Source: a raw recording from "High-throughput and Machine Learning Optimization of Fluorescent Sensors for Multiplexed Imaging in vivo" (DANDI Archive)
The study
A project that optimizes genetically encoded fluorescent sensors and asks how well they report neuronal activity in vivo. Neurons in the primary visual cortex of living mice expressed one calcium indicator, green (eGCaMP2+ or jGCaMP7s) or red (jRGECO1a or jRCaMP1b), and several fields and depths per mouse were filmed by two-photon microscopy.

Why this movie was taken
It is one of many recordings in the collection, not chosen for what it shows, and may be uneventful. Mouse G05 (P90), imaging site 2, field 1, 110 µm deep; sensor jGCaMP7s (labelled AAV9), green, brighter as calcium rises with firing. Activity is spontaneous; no stimulus is given. Left: fluorescence in gray, fixed contrast. Right: dF/F of the same field against each pixel's 25th percentile in this clip, smoothed, from -13.9% (black) to +112.2% (white); its fine flickering grain is noise. The clip covers 0 to 59.6 s in 150 frames, about 0.4 s apart, each averaging 12 raw frames taken at 30 Hz, so faster events are blurred. It is an excerpt (raw frames 2643-4442 of 9640). Motion and bleaching are not corrected. Scale not recorded.

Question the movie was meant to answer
Does jGCaMP7s fluorescence change in this field during spontaneous activity, and if so where, when and for how long?

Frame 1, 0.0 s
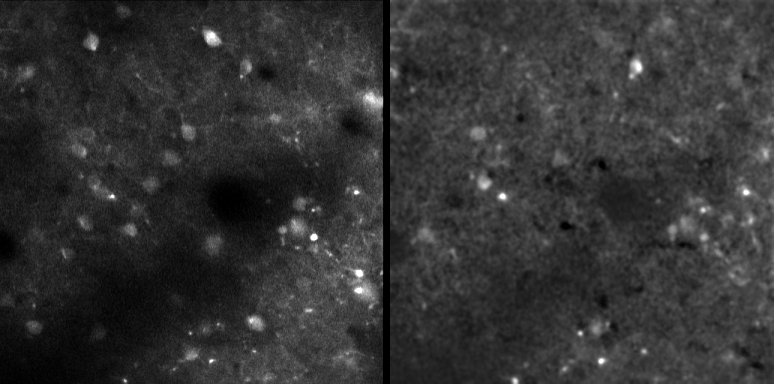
Neurons in the superficial visual cortex, probably near the layer 1 to layer 2/3 border at this depth, carry jGCaMP7s in their cell bodies and neurites. Scattered somata lie in a haze of unresolved neuropil, with thin processes and small bright puncta that are probably varicosities or dendrites crossing the focal plane. The large dark round gap and the dim band beside it fit a blood vessel, which holds no sensor, and the shadow of vessels above.

When a neuron fires, voltage-gated channels admit calcium, which binds the sensor's calmodulin domain and brightens its fluorophore. jGCaMP7s is known for high sensitivity and slow decay, so even a brief burst should leave a signal lasting a second or more. With no stimulus, the recording probes ongoing cortical activity.

Calcium is already raised at two scales. The neuropil stands about 15% above its baseline across most of the tissue, so many axons and dendrites probably share recent input. On top of this, a sparse subset is stronger: one modestly bright soma near the top, at about 90%, with a small spot beside it, two somata and a punctum left of the vessel, and a cluster of cells and puncta on its other side. The brightest upper soma is only modestly above its surroundings, so much of its brightness probably reflects expression or steady calcium. Whether these signals are decaying transients cannot be told from one frame.

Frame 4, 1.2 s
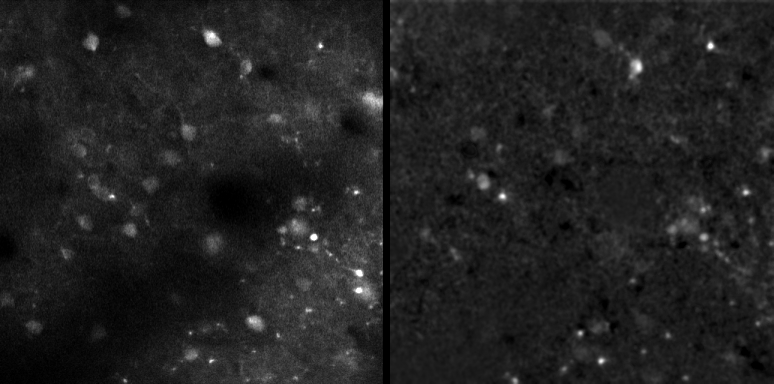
Population activity is subsiding while a few elements stay active or switch on. The diffuse neuropil dF/F falls steadily, from about 15% to near baseline, so calcium is probably clearing from many unresolved axons and dendrites after a shared bout of input that began before the clip. One of the two somata raised left of the vessel fades too, while its lower neighbour fades less.

The strongly active upper soma stays high throughout, more consistent with continued firing or slow sensor unbinding after a large burst than with a single brief spike. A punctum in the upper right appears by 0.4 s and remains bright, with a faint thread beside it. This is probably calcium entering a bouton or a crossing dendrite, though a small focal shift could contribute.

The brightest upper soma becomes easier to see from 0.8 s, but only because the neuropil around it falls faster: its own dF/F declines from about 32% to 20%. Its calcium is therefore probably decaying slowly rather than rising. Faint beads lie between it and the active soma by 1.2 s, though they do not establish a connection.

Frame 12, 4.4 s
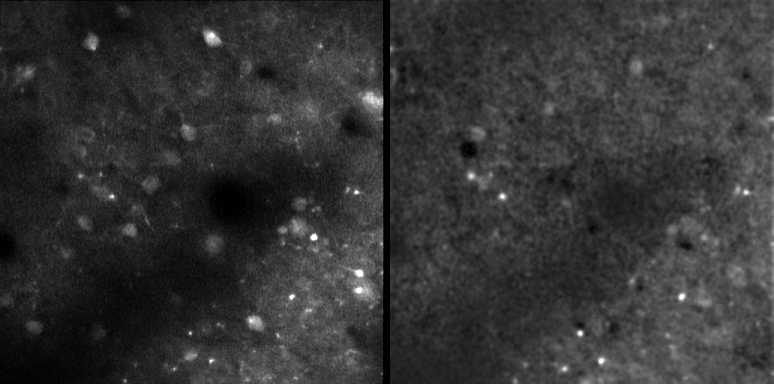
Shared network activity returns in brief pulses as individual transients die away. Neuropil dF/F stays low through 2.4 s, lifts weakly at 2.8 s, pulses to about 15% at 3.6 s, drops to 6% at 4.0 s and climbs again to 15% at 4.4 s. The last rise is strongest in the bright tissue below and right of the vessel (about 26%), and such regional weighting favours calcium entering many axons and dendrites together over a global brightness change. This is probably renewed synchronous spontaneous input. Most somata do not brighten with it, so any spiking is sparse.

The strongly active upper soma decays over about 3 s, as do its brighter neighbour and the upper-right punctum. This fits firing that has stopped, with calcium extrusion and slow sensor unbinding setting the tail. The beaded process beside the right-hand cluster also fades.

A punctum left of the vessel switches on at 1.6 s and stays high for about 3 s, and another at lower right appears by 3.2 s and persists. These could be active boutons. A soma-sized dip above the left punctum marks a cell whose fluorescence has been falling smoothly since the start, so it is more likely a neuron going quiet than one lost by a jump in focus.

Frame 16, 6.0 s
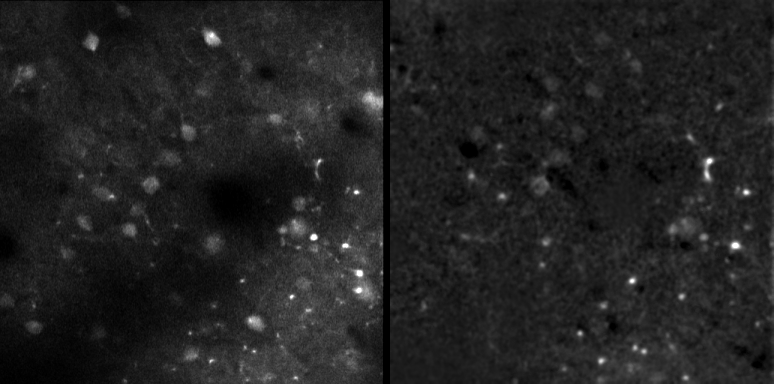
The shared bout peaks and ends quickly, while a few cells and processes outlast it. Neuropil dF/F crests at 4.8 s, at about 27%, across most of the tissue around the still-dark vessel, then falls back to 5% by 5.6 s and to near baseline by 6.0 s. Many axons and dendrites probably received a brief synchronous input, then cleared their calcium.

Several somata above and left of the vessel brighten at the crest and fade more slowly, as expected if they spiked and jGCaMP7s unbinds slowly. They remain a small minority of the visible cells. A soma left of the vessel follows, peaking at 5.2 s with a ring-shaped signal, consistent with sensor excluded from the nucleus, and is still raised at 6.0 s.

At 5.6 s, as the neuropil collapses, a curved process right of the vessel lights up strongly, along with a punctum near the right-hand cluster, and both persist. This is probably calcium entering a dendrite or axon and a bouton, driven separately from the bout that has just ended. A small focal shift cannot be excluded, but the neighbouring cells hold their place and sharpness through this step.

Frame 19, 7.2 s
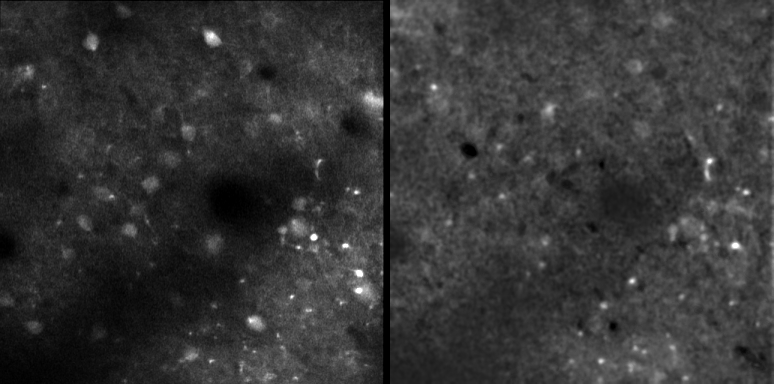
A second shared bout begins about 2 s after the last crest. Neuropil dF/F stays low through 6.4 s, jumps to about 14% across most of the tissue by 6.8 s and reaches about 17% by 7.2 s. The shadowed tissue at lower left rises at the same moment but less. Calcium is probably entering many axons and dendrites together as synchronous input returns, perhaps as part of the slow spontaneous fluctuations known in cortex.

Somata recruited by the previous bout had mostly faded by 6.4 s, and the ring-shaped cell sinks into the neuropil by 6.8 s, so its transient lasted roughly 1.5 s. One soma above and left of the vessel, active in that bout, dims and then brightens again by 7.2 s, which suggests renewed spiking. Few other somata clearly exceed the surrounding neuropil.

A punctum at upper left switches on at 6.4 s, before the neuropil rise, and persists, so it may be an independently active bouton. The curved process stays high without clear decay, so its calcium is not tied to the neuropil's fall and rise. The soma-sized dip left of the vessel stays fixed, as expected of a cell that remains quiet.

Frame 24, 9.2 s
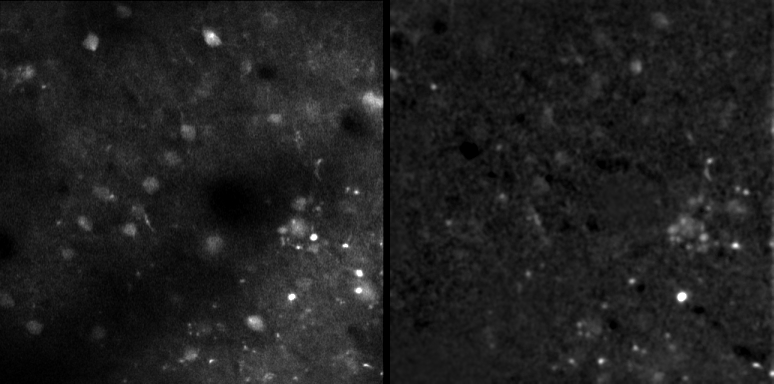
The shared input surges once more and then stops. Neuropil dF/F falls only to about 9% at 7.6 s, climbs from 8.0 to a second crest of 18% at 8.4 s, then drops to near baseline by 9.2 s. The incomplete dip suggests either a separate bout or a second pulse of the same one. Crests have so far come at intervals from about 1 to 2.5 s, so the synchronous input to these axons and dendrites looks irregular.

A soma above the vessel brightens sharply at 8.0 s, and another near the top edge rises with it. Both outlast the neuropil, as expected if they spiked and then cleared calcium slowly. The right-hand cluster also stays raised, so its cells and puncta are probably active beyond the shared input.

A lower-right punctum intensifies strongly at 8.4 s and remains very bright as the neuropil collapses. It was already visible, which favours calcium entering a bouton or crossing dendrite, but focal drift is possible. The curved process now fades, consistent with a transient decaying over seconds.

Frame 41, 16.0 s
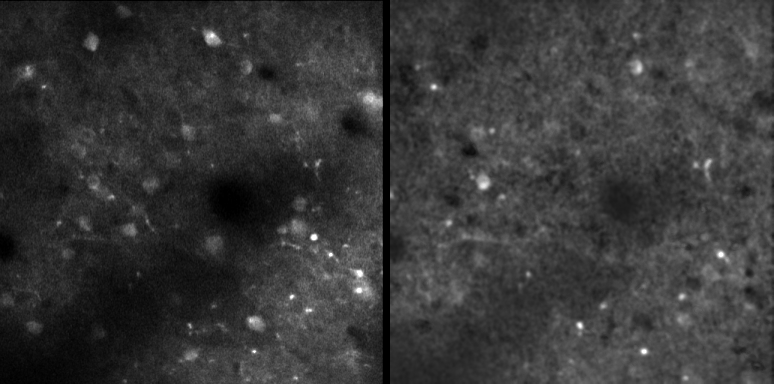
The cortex goes quiet for several seconds, then shared input returns strongly. From 9.6 to 12.8 s neuropil dF/F lies mostly a few percent below its baseline, so resting calcium in most axons and dendrites is probably low. Weak, brief rises follow at 13.2 and 14.4 s, the second reaching about 9%, before the neuropil sinks again at 15.2 s and then climbs to 19% across the tissue by 16.0 s. Calcium is probably entering many processes together again.

Local activity continues without strong shared drive. The curved process jumps again at 12.4 s, when the neuropil is lowest, and a punctum below the right-hand cluster turns on at 11.6 s, both persisting. The cluster fades, and the intense lower-right punctum decays over several seconds. A soma left of the vessel rises from 13.2 s, jumps with the weak pulse at 14.4 s and climbs again by 16.0 s, so it probably spikes repeatedly. Its quiet neighbour above has dimmed to the level of the neuropil. Above the vessel, neighbouring somata light up at 13.2, 14.4 and 16.0 s in turn, each for about a second or two, which suggests sparse firing in different cells rather than one shared event.

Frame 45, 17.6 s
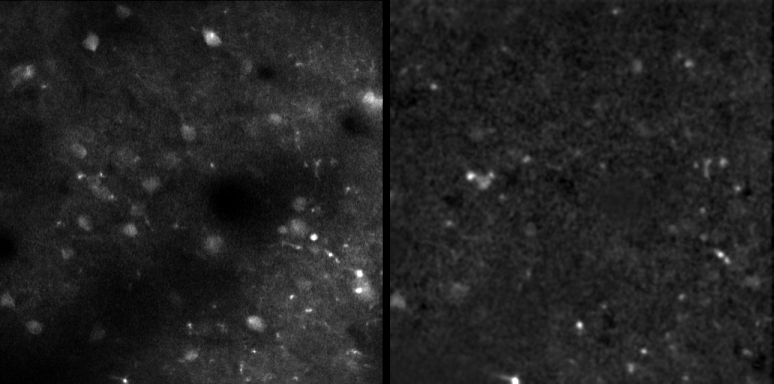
The shared bout crests at 16.4 s, at about 29%, and collapses within about 1.2 s. Neuropil dF/F is falling by 16.8 s and is near baseline by 17.6 s, so many axons and dendrites have probably cleared calcium together. The soma above the vessel stays raised through the crest and then fades but lingers at 17.6 s, as expected if spiking stopped and jGCaMP7s slowly unbound.

The long-quiet soma left of the vessel brightens with this bout. Its fluorescence roughly doubles from 15.6 to 16.8 s and then decays, filling in its dip, so it probably spiked along with the shared input. The active soma below it fades while a punctum beside it switches on at 17.2 s, and the two together form an irregular V by 17.6 s. The punctum had been active near the start of the clip, so it is probably a bouton or crossing neurite firing again.

Other small elements outlast the bout. A punctum beside the curved process brightens at 16.4 s and persists, and an upper-right punctum and one at the bottom edge switch on at 17.2 s, the latter becoming very bright. These could be boutons or crossing dendrites firing independently of the shared drive.

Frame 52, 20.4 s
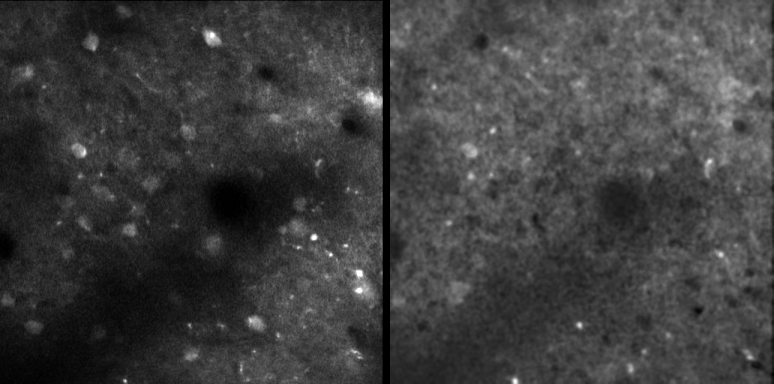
Shared input returns after about 2 s of quiet, and the bout is still building. Neuropil dF/F stays low through 19.2 s, lifts faintly at 19.6 s, jumps to about 14% at 20.0 s and climbs to 24% by 20.4 s, most strongly above and right of the vessel. Calcium is again probably entering many axons and dendrites together, weighted toward the upper tissue this time. This onset comes about 4 s after the last, so the bouts look irregular rather than paced.

One soma left of the vessel begins brightening at 19.2–19.6 s, just as the neuropil stirs, and stands well above it by 20.4 s; it probably spikes with this input, as it did in the last bout. A thin process at upper left also starts to brighten at 19.6 s. The V formed by a punctum and the soma beside it fades.

During the quiet, the curved process strengthens from 18.0 s, jumps at 18.8 s and stays raised, while a thin process at the top edge peaks near 18.4 s and fades by 19.6 s. These suggest local activity without shared drive. An upper-left soma sits slightly below its baseline, as it did in earlier quiet spells, so it is probably simply inactive.

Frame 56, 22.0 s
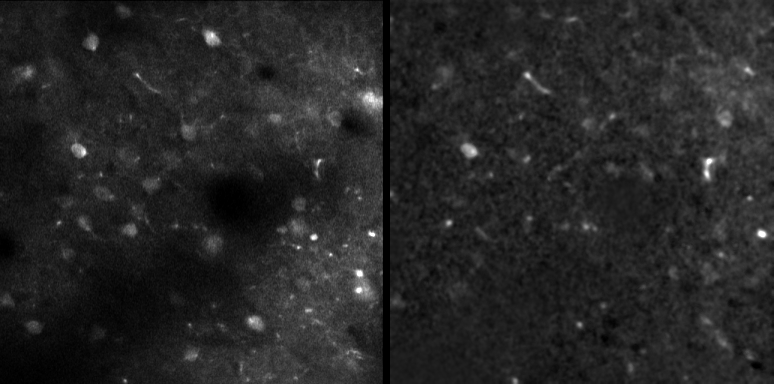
The shared bout crests at 20.8 s, at about 31%, eases by 21.2 s, and collapses to near baseline by 22.0 s. Its roughly 2 s span resembles earlier bouts, so many axons and dendrites have probably lost their common drive and cleared calcium.

The soma left of the vessel jumps above 100% at 20.8 s and stays bright after the collapse, as expected if it fired a burst during the bout and jGCaMP7s is slowly unbinding. A soma beside the small vessel at right peaks at 20.8–21.2 s, then decays with a dimmer centre, consistent with nuclear exclusion of the sensor. A crescent at the large vessel's rim rises and falls with the bout, so it may be a cell or neurites squeezed against the vessel wall that share its input.

Neurites outlast the shared input. The thin process at upper left intensifies at 20.8 s and persists, a right-edge punctum switches on at 21.6 s, and the curved process flares at 22.0 s, just as the neuropil bottoms out, suggesting independent calcium entry. The many structures that light up together at 20.8 s coincide with the bout's crest, so shared activity explains them more simply than a change of focus.

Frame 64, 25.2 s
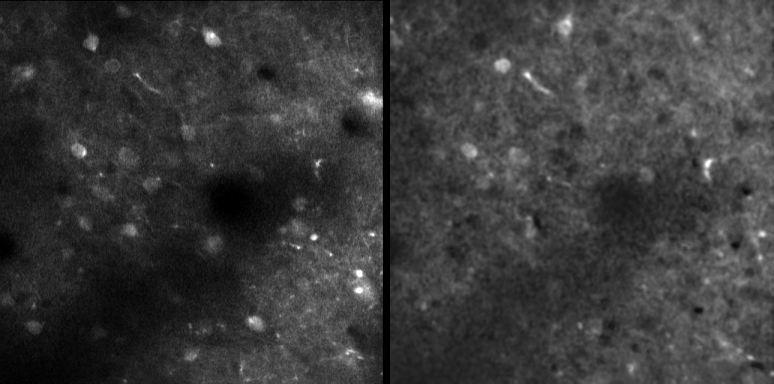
Shared input returns after a quiet spell and is still building at 25.2 s. Neuropil dF/F sinks to about −5% by 23.2–23.6 s, lifts at 24.0 s, then rises to 10% at 24.4 s and 20% at 25.2 s, so calcium is probably entering many axons and dendrites together. This onset again follows the last by about 4 s, but too few bouts are seen to establish a rhythm.

Recruitment of somata is selective. A dim cell beside the brightest upper soma lights up by 24.8 s, and another near the thin upper-left process rises with it and peaks at 25.2 s with a ring-like outline, so both probably spike. The brightest upper soma instead stays dark against the raised neuropil, so its fractional rise is smaller. The soma left of the vessel decays until 24.0 s, then brightens modestly.

The curved process peaks during the quiet, at 23.2–23.6 s, and weakens slightly as the bout builds, which supports local activity. New punctate dips right of the vessel mark small structures, bright at other times, that have fallen below their usual level. They may be boutons gone quiet, though slight focal drift could also dim them.

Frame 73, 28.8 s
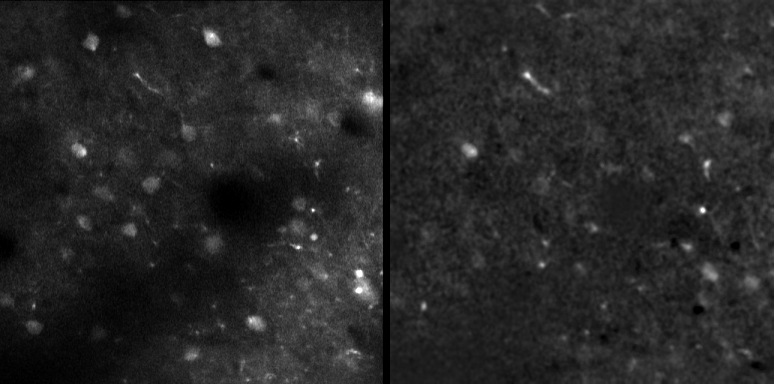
The shared bout crests at about 26 s and drains in steps. Neuropil dF/F reaches 31% at 26.0 s, falls to about 10% by 28.0 s, rebounds briefly to 16% at 28.4 s and is down to 5% at 28.8 s. Counting its build-up, it lasted about 4.5 s, longer than earlier ones, so the common drive to these axons and dendrites was probably more sustained and came in more than one pulse.

Several cells rise at the crest and outlast it. The soma left of the vessel jumps at 25.6 s, peaks near 26.0–26.4 s and decays gradually, while its neighbour fades sooner. The soma beside the small vessel, two below the right-hand cluster and patches at the large vessel's rim also linger, as expected from spiking followed by slow sensor unbinding.

The thin upper-left process flares at 27.6 s as the neuropil falls, and a punctum below the curved process switches on at 27.6 s and strengthens through 28.8 s, suggesting independent calcium entry. A faint thread joins the curved process to a new spot, so both may belong to one neurite.

The ring-like soma loses its signal progressively, from its peak at 25.2 s to the level of the neuropil by 26.4 s, as expected of one brief burst early in the bout.

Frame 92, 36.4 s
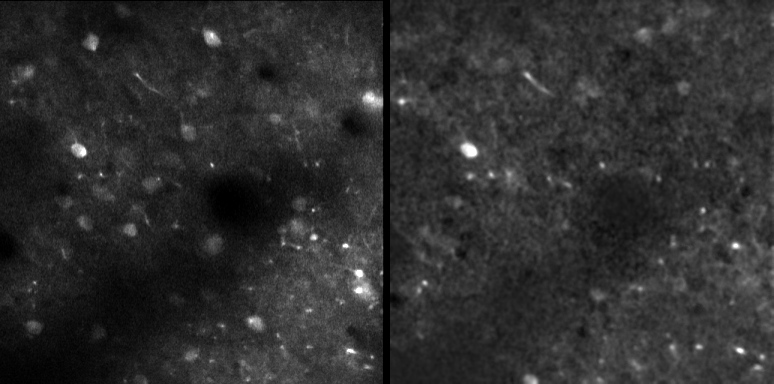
Two more shared bouts arrive, separated by a deep quiet. Neuropil dF/F peaks at about 15% at 31.2 s, flickers at 32.4 s and sinks to −6% at 33.6 s, then builds from 34.4 s to a broader crest of 17–18% at 35.6–36.0 s and dips to 11% at 36.4 s. Many axons and dendrites probably received and lost common input twice, the second time for longer.

The soma left of the vessel follows both bouts: it strengthens from 29.6 to 31.2 s, decays until 34.0 s, then jumps at 34.4 s and outlasts the neuropil. Renewed spiking with slow sensor unbinding fits this well. A soma at the bottom edge also brightens with each bout. The thin upper-left process dims in the quiet and recovers at 34.8 s, so part of its calcium follows the shared drive.

The soma just below the left one, active earlier in the clip, lights up again by 30.4 s, before the first crest, and has a second rise at 32.4 s, so it probably fires more than once. Puncta occupy that area by 36.4 s. A process beside the right-hand cluster flares in the quiet, at 33.6–34.0 s, and stays bright for about 3 s. The dark patch beside it lies among cells that remain visible in raw fluorescence, so local calcium entry is likelier than a large shift of the tissue.

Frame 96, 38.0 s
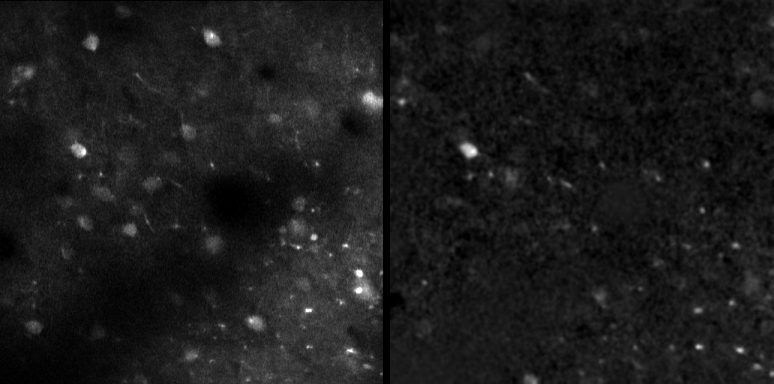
The shared bout has a second, brief surge before it ends. Neuropil dF/F rises again to 15% at 36.8 s, then falls from 37.2 s to slightly below its baseline by 38.0 s. Many axons and dendrites probably received one more pulse of common input and then cleared calcium.

The soma left of the vessel stays very bright and dims only slightly as the neuropil collapses. Prolonged firing or slow sensor unbinding after a large burst could explain this. A diffuse, soma-sized patch below it is strongest around 36.8–37.2 s and then fades slowly, possibly a weakly active cell slightly out of focus. The bottom-edge soma also outlasts the bout. The thin upper-left process weakens steadily, as expected as its calcium clears.

Puncta below the vessel and at lower right both appear at 37.2 s. The first soon dims, while the second persists. They may be active boutons. A small focal shift could also reveal both at once, but the lower-right one was visible earlier at the same place, which favours renewed calcium entry there.

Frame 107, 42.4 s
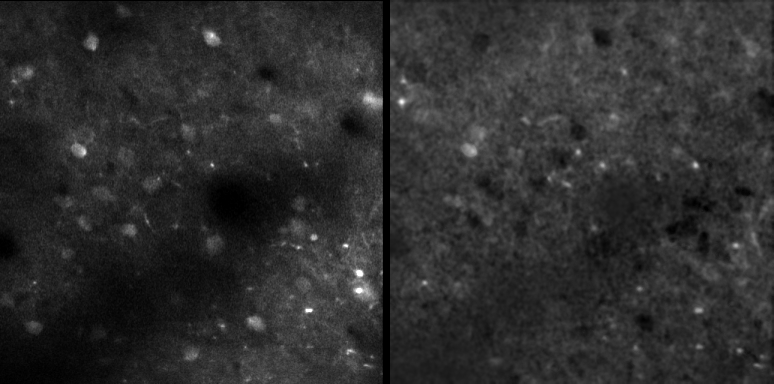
The cortex stays quiet for about 4 s, then shared input returns. Neuropil dF/F remains a few percent below its baseline through 42.0 s and jumps to 11% by 42.4 s, most strongly in the upper tissue, so calcium is probably entering many axons and dendrites together again.

The soma left of the vessel decays smoothly through the quiet, as expected if its firing stopped and jGCaMP7s slowly unbound. It and a fainter neighbour jump with the new bout.

Individual neurites activate during the lull at different times: a beaded thread along the vessel's upper rim at 39.6 s, gone by 40.0 s; a curved process below and left of the vessel with a lower-left punctum by 40.8 s, both soon fading; and a wavy process farther up by 41.6 s. This suggests separate axons or dendrites firing without shared drive.

At 42.4 s the brightest upper soma, another soma above the vessel and the right-hand cluster look dark against the raised neuropil. They had already been dimming gradually through the quiet, and they stay in place when the bout arrives. Their calcium has probably drifted to a low resting level and recovers more slowly, or less, than that of the neuropil, so the dark spots do not require movement.

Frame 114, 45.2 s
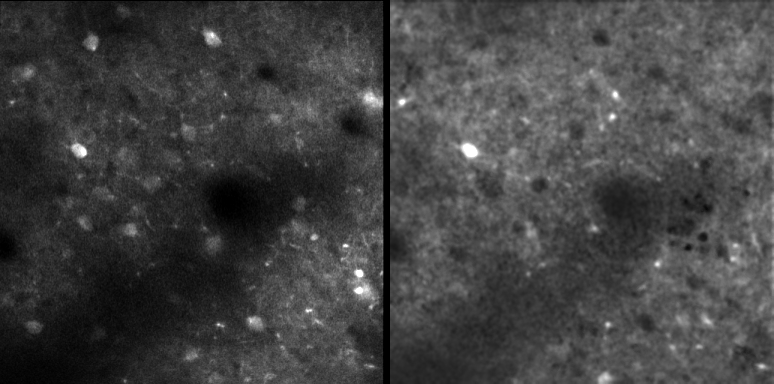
Two shared bouts follow closely, and the second is still building at 45.2 s. Neuropil dF/F crests at 20% at 42.8–43.2 s, collapses to 1% by 44.0 s, then lifts from 44.4 s and reaches 27% at 45.2 s. Many axons and dendrites have probably cleared calcium and then received common input again, only about 2 s after the previous onset, so bout spacing remains irregular.

The soma left of the vessel brightens with the first bout, stays high through the gap and climbs further with the second. Fresh spiking probably adds calcium before the sensor has unbound. Its upper neighbour fades by 43.6 s, and a soma on its vessel side rises at 42.8 s but is nearly gone by 44.0 s, so they probably fired less. A second bottom-edge soma, to the side of the one active before the lull, brightens at 42.8 s and then far more strongly by 45.2 s, so it joins both bouts.

The wavy process fades in the gap. Above the vessel, one punctum flares at 44.8 s and a second, briefly raised earlier, brightens at 45.2 s; these may be boutons or crossing dendrites. The right-hand cluster stays dark against the neuropil in both bouts, yet its cells remain visible in raw fluorescence, so they are probably quiet rather than lost from focus.

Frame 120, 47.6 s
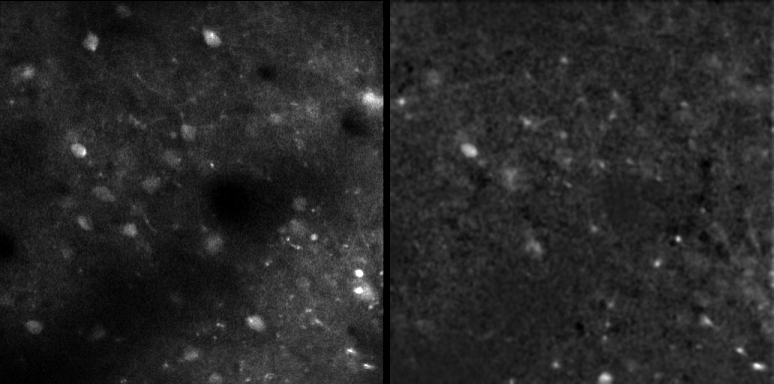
The second shared bout crests at 46.0 s, the strongest of the clip so far at about 35%, and drains in steps: neuropil dF/F falls through 46.8 s, holds near 18% at 47.2 s, then drops to 5% by 47.6 s. The common drive to many axons and dendrites probably weakened before stopping, and their calcium then cleared.

The soma left of the vessel dims gradually from 46.4 s but outlasts the neuropil. The bottom-edge soma does the same after rising above 100% at 45.6–46.4 s, probably a burst of spikes followed by slow sensor unbinding. A short beaded thread beside the left soma appears at 46.4 s and may be its dendrite. A diffuse patch below it emerges at 45.6–46.0 s and persists, possibly a weakly active, out-of-focus cell.

The two puncta above the vessel fade, while lower-right puncta brighten at 46.4 s and stay bright, suggesting separately active boutons or neurites. Dark dips in the right-hand cluster fill in partly near the crest and return as the neuropil falls. Its cells stay visible throughout, so their small changes probably follow the neuropil around them, with little spiking of their own.

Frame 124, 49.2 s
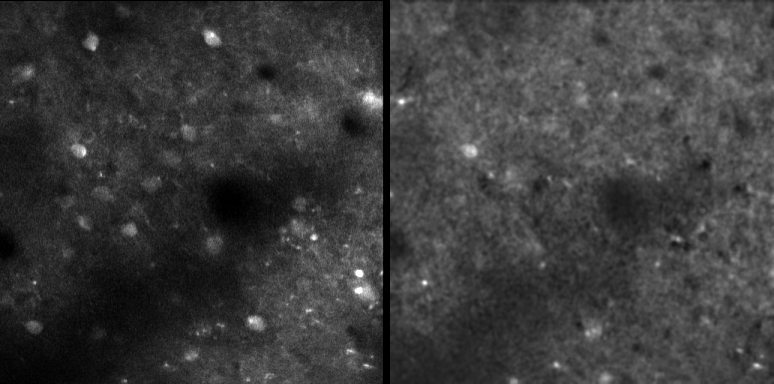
The cortex pauses only briefly before another shared bout begins, and it is still building at 49.2 s. Neuropil dF/F stays near baseline through 48.4 s, jumps to 15% at 48.8 s and reaches 22% at 49.2 s. Calcium is probably entering many axons and dendrites together again, about 4 s after the last onset.

Somata join weakly so far. The soma left of the vessel remains bright and rises no more than the neuropil around it, unlike in several earlier bouts, so its signal may be mainly slow sensor unbinding. The bottom-edge soma fades until 48.4 s and then barely recovers as the neuropil rises. A brighter soma nearby rises slightly at 49.2 s, but a dark edge beside it makes that change uncertain.

A lower-left punctum appears at 48.0 s, peaks around 48.4 s and begins fading by 49.2 s, so this possible bouton activated before the shared input. The right-hand cluster is dimmest at 48.0 s, when the neuropil is also low, and starts to recover as the bout builds, as expected if its quiet cells share the surrounding signal.

